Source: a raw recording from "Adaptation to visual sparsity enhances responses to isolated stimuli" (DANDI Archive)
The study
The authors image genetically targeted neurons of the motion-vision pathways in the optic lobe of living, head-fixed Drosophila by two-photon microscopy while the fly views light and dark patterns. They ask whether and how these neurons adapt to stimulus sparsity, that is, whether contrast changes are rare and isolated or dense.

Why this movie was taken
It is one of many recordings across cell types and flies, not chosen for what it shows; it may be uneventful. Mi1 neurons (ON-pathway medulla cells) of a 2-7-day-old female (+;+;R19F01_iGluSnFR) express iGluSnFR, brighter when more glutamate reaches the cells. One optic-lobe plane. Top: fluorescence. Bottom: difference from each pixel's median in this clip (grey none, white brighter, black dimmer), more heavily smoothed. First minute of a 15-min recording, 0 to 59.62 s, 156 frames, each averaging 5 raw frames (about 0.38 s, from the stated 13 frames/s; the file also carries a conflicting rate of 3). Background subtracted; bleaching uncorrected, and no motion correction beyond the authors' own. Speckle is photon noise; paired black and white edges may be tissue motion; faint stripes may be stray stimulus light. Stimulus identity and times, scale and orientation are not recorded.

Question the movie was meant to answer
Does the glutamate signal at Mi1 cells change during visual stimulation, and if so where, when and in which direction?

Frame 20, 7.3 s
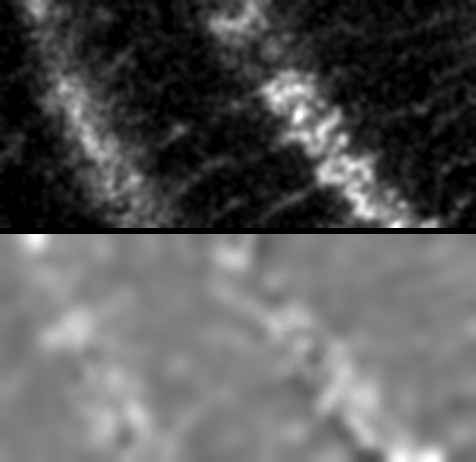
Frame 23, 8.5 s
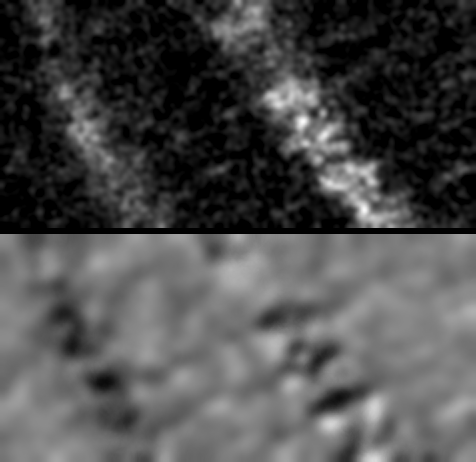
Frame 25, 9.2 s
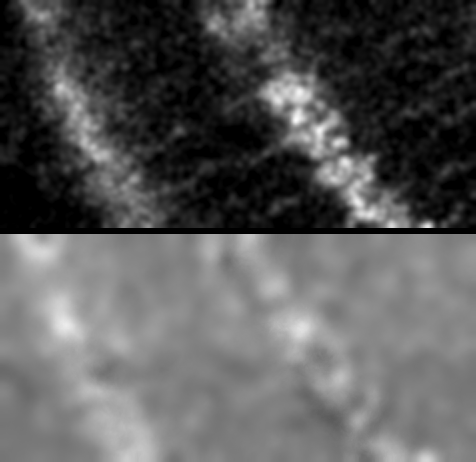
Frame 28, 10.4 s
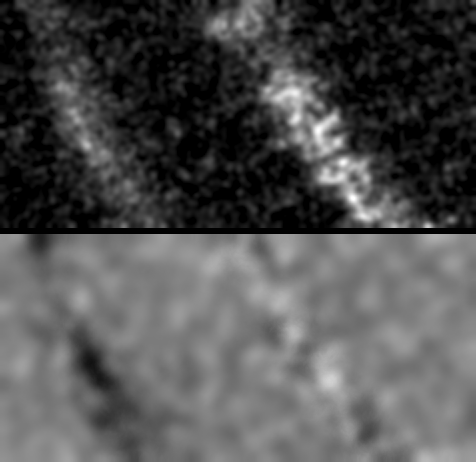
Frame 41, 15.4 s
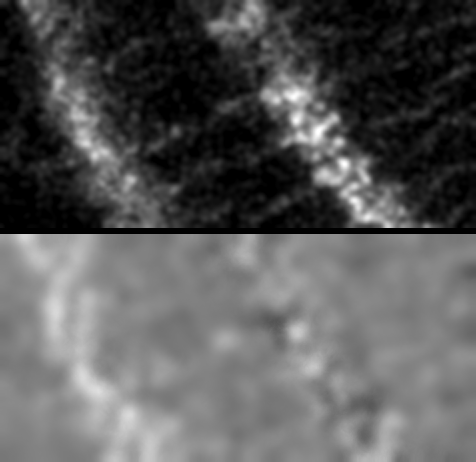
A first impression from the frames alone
Local travelling bursts are much larger than rebounds after whole-layer flashes. Seen: rebounds after the regular pulses reach about 8-23% above the median, while single stretches during waves reach about 40-70%, after quiet intervals of several seconds. The comparison is uneven, because the first are whole-layer averages and the second are local values. Inference: a local or rare contrast step may release more glutamate than a dense, widespread flash, through surround inhibition in L1 or recovery from adaptation. This bears directly on the sparsity question, but stimulus contrast is unknown.

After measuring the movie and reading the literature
Local bursts modestly, inconsistently exceed flash rebounds
In one layer of a fly's visual brain, glutamate bursts that sweep along the layer look several times larger than the rise after each whole-field flash, but in equally small patches the gap is only about 1.3- to 1.9-fold and is clear in only two of five flies.

The tests that would decide the biology, varying stimulus size, contrast and interval, cannot be run: no stimulus log exists. What can be tested is whether the gap survives matched measurement. It does, at reduced size, in 2 of 5 flies.

Mi1 cells carry a glutamate sensor. In the dim left layer the signal falls during light and rises when light ends. Seven light pulses about 2 s apart are recognisable from photon noise, each followed by a rebound of 11-29% averaged over the layer. Later, four events sweep along the layer and reach 42-71% in the largest strip. Events at nearly the same times in other flies, and in a GCaMP fly, argue for stimulus-driven activity rather than motion. Moving edges or bars are inferred.

In the same strips and equal windows, all four waves exceed all seven flashes in the main movie, in 8 of 8 strips. The ratio is 1.8-1.9 with a fixed baseline, 1.5-1.6 with a rolling one and 1.3-1.4 as a step from the preceding dip. Only eleven events support this, in one fly. rec_16123746 repeats it (1.95; 1.44-1.54 rolling), although with a rolling baseline only two of its four waves exceed every flash. rec_16123944 is positive only by step and negative by two-frame sum. rec_16123700 and rec_16123918 do not repeat it.

Averaging clearly inflates the reader's gap: it lowers wave peaks 1.2- to 2.2-fold but flash peaks by at most 1.3-fold in the main movie. Spatial averaging could thus produce much of the impression, but not the matched-strip excess. Five-frame averaging and a one-minute excerpt remain limits: raw timing cannot be recovered, and four waves are few. My earlier idea that frame timing makes rebounds small failed its test (pooled Spearman 0.07, p=0.69, 35 flashes).

The cause is untested. Surround inhibition is plausible, by analogy with Tm9. Higher contrast or longer preceding light would serve equally. Recovery from adaptation is weakly opposed by a small first rebound in main, though one other fly shows its largest rebound first.

PMC6845231, opened, already shows Mi1 dendritic glutamate rising at full-field light OFF. What is left is an inconsistent local-to-full-field ratio. The L1 origin is also unsure: fibres continue beyond the bright band only, suggesting the dim layer may be the deep one, where Mi9 is a candidate; published M9/10 signals, however, were weak and rose to both polarities. The source paper was not found. I score this low.

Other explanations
All concern only the remainder in 2 of 5 flies; none was tested directly.
A. Surround inhibition, about 35%. For: local excess in matched strips; antagonistic surrounds and weaker full-field OFF responses are reported for Tm9. Against: not robust in 3 of 5 flies; the step excess is only 1.24-1.37 in the two positive flies.
B. Different contrast or preceding light, about 40%. For: the largest main wave (146-147) follows about 2.5 s of dimming from about frame 139, against about 1 s for flashes. Against: the wave at 73 has little mean preceding dip (-0.05) yet one strip reaches 0.58. Contrast is unknown.
C. Recovery from adaptation, about 10%. Against: in main the first flash, after about 4 s without flashes, has one of the smallest rebounds (0.13) and rebounds do not decline over the train. Other flies differ: in rec_16123918 the first flash is the largest (0.31). For: waves follow longer gaps.
D. Selection of maxima, photon noise or baseline, about 10%. Wave windows were chosen after viewing the kymographs; common windows for all flies left main unchanged and lowered rec_16123746 to 1.32-1.78. Baseline choice reverses the sign in rec_16123700.
E. Tissue motion or focus, about 5%. Against: small shifts at waves; ordered sweeps at nearly the same times in several flies, near GCaMP epochs. Focus shift out of plane was not measured.

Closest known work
Nearest: PMC6845231 (opened). Mi1 iGluSnFR rises at light OFF and falls at light ON in M1 and M5; in M9/10 signals are weak and rise to both. Same sensor, cell and sign; its passages use 5-s full-field flashes for this, with moving edges for T4/T5 calcium. Left as new: only a local-to-full-field ratio for Mi1 glutamate, seen in 2 of 5 flies with unknown stimuli.
PMC8371135 (opened): Tm9 and CT1 have centre-surround receptive fields; sharper Tm9 surrounds go with weaker full-field OFF responses. Same principle; other cells, calcium.
PMC13211874 (opened): C2/C3 feedback suppresses full-field T4 responses and C2 reduces Mi1 gain; cites earlier centre-surround work. Calcium.
PMC8967382 (opened): L1 contrast and luminance calcium; off-screen ROIs respond with opposite polarity. No such ratio in the passages read.
PMC5435463 (opened): Mi9 is glutamatergic and probably OFF-responsive, with terminals at M10 T4 dendrites.

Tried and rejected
Several-fold ratio: falls to 1.3-1.9 in matched strips. Frame timing as a general cause of small rebounds: tested and not supported. Registration jumps as the cause of waves: rejected. Progressive adaptation over the flash train: no decline in main. One extreme wave as sole driver: ratios of 1.4-1.5 remain without it in main and rec_16123746. Bleaching or baseline: changes the size in main and reverses rec_16123700. Post-hoc windows: common windows keep main, weaken rec_16123746 and lower rec_16123700.

